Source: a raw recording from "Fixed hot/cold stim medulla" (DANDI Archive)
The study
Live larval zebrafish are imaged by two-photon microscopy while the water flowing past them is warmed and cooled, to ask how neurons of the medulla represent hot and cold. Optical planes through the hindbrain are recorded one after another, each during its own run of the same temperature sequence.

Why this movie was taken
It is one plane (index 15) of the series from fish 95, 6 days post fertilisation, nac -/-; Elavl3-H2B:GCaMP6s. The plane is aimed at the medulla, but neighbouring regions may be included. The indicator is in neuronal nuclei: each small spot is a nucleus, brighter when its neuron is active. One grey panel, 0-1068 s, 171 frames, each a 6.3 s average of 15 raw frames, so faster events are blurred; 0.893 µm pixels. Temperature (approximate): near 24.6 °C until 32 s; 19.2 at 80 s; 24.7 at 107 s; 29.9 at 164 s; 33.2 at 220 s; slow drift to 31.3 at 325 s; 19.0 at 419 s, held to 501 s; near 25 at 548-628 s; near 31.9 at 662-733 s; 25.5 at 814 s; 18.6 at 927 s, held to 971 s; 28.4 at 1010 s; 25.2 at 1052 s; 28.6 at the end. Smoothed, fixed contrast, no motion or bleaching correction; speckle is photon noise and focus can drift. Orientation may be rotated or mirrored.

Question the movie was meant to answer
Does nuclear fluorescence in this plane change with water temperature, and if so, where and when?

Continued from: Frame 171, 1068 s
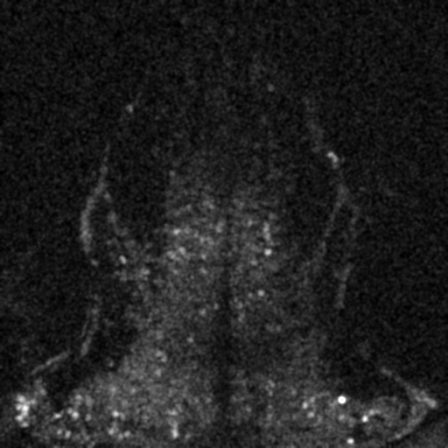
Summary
In other work on larvae, sensory neurons report water temperature to hindbrain circuits, where some neurons encode temperature, others its change, and their output adjusts swimming. Here nuclear GCaMP6s reports this activity slowly, over seconds. Few neurons stood out at neutral temperature (0 s). Nuclei brightened on both sides of the midline in all three cold periods: near 75-88 s, 400-440 s and 905-974 s. The midline clusters and a flank group in the broad end, probably the front of the hindbrain, lit up in closely similar arrangements each time, and the flank nuclei went dark within about 12 s early in the first and last rewarmings. In the second hold many broad-end nuclei faded from about 446 s; in the third most stayed bright to 967 s. Warming to about 32 °C recruited no quick, consistent population, although a broad-end column appeared late in both heat periods (251-320 s, 716-773 s) and again near 25 °C at 999 s. Brief bursts on both sides, strongest at 559 s, were not tied to one temperature. Non-neural rim tissue often changed too, so tissue movement produced much of the turnover. At 685 s the whole image brightened two- to fourfold, unevenly between the sides; this is optical, not neural.

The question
Yes, with cold: nuclear fluorescence in this plane rises in the midline clusters, the broad-end flank and the outer edge in each cold period. When only moments with a similar rim pattern are compared, the colder ones are brighter, most clearly in the clusters and flank. In three other planes of this fish, recorded in separate runs, nuclei also brightened in the same three cold periods, including a plane whose anatomy stays in view. A plane from another fish brightened in warmth as well, so this may not hold for every animal. Against a simple code, outer-edge neurons are also visible in warm water (276 s, 1068 s). The rim pattern follows recent temperature change and relaxes over about one to two minutes, so the plane probably shifts in depth as water warms or cools and drifts back when it holds steady. That shift can imitate cooling-rate coding and adaptation. A cold-driven population is therefore likely, but the tuning of single neurons, and any heat response, remain unproven.

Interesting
First, some neurons faded during constant cold in the second hold (446-503 s) while one stayed bright to 521 s, yet most held through the third (927-967 s). The rim moved more in the second hold, so movement may explain more of the fading than adaptation does. Confidence is moderate. Repeated cold steps, imaged in volume with a calcium-independent nuclear marker, would separate them.

Second, at 974 s midline-cluster neurons form roughly matching groups on both sides, stepped along the body axis. They may belong to repeated hindbrain cell groups sharing cold-related or motor input. Beaded spots in the loops beside the hindbrain also brighten in cold and may be cranial ganglion neurons. The pattern is clear, its meaning a guess. Atlas registration and transmitter labels could test it.

Third, clusters and broad-end columns flash together on both sides for about 6 s (126, 214, 559, 748 and 1030 s), in neutral water and while the water warms, starts to cool or cools gently. The rim gains slightly too. Swim bouts that drive motor circuits and move the tissue are a likely cause; confidence is low to moderate. Simultaneous tail recording would decide.

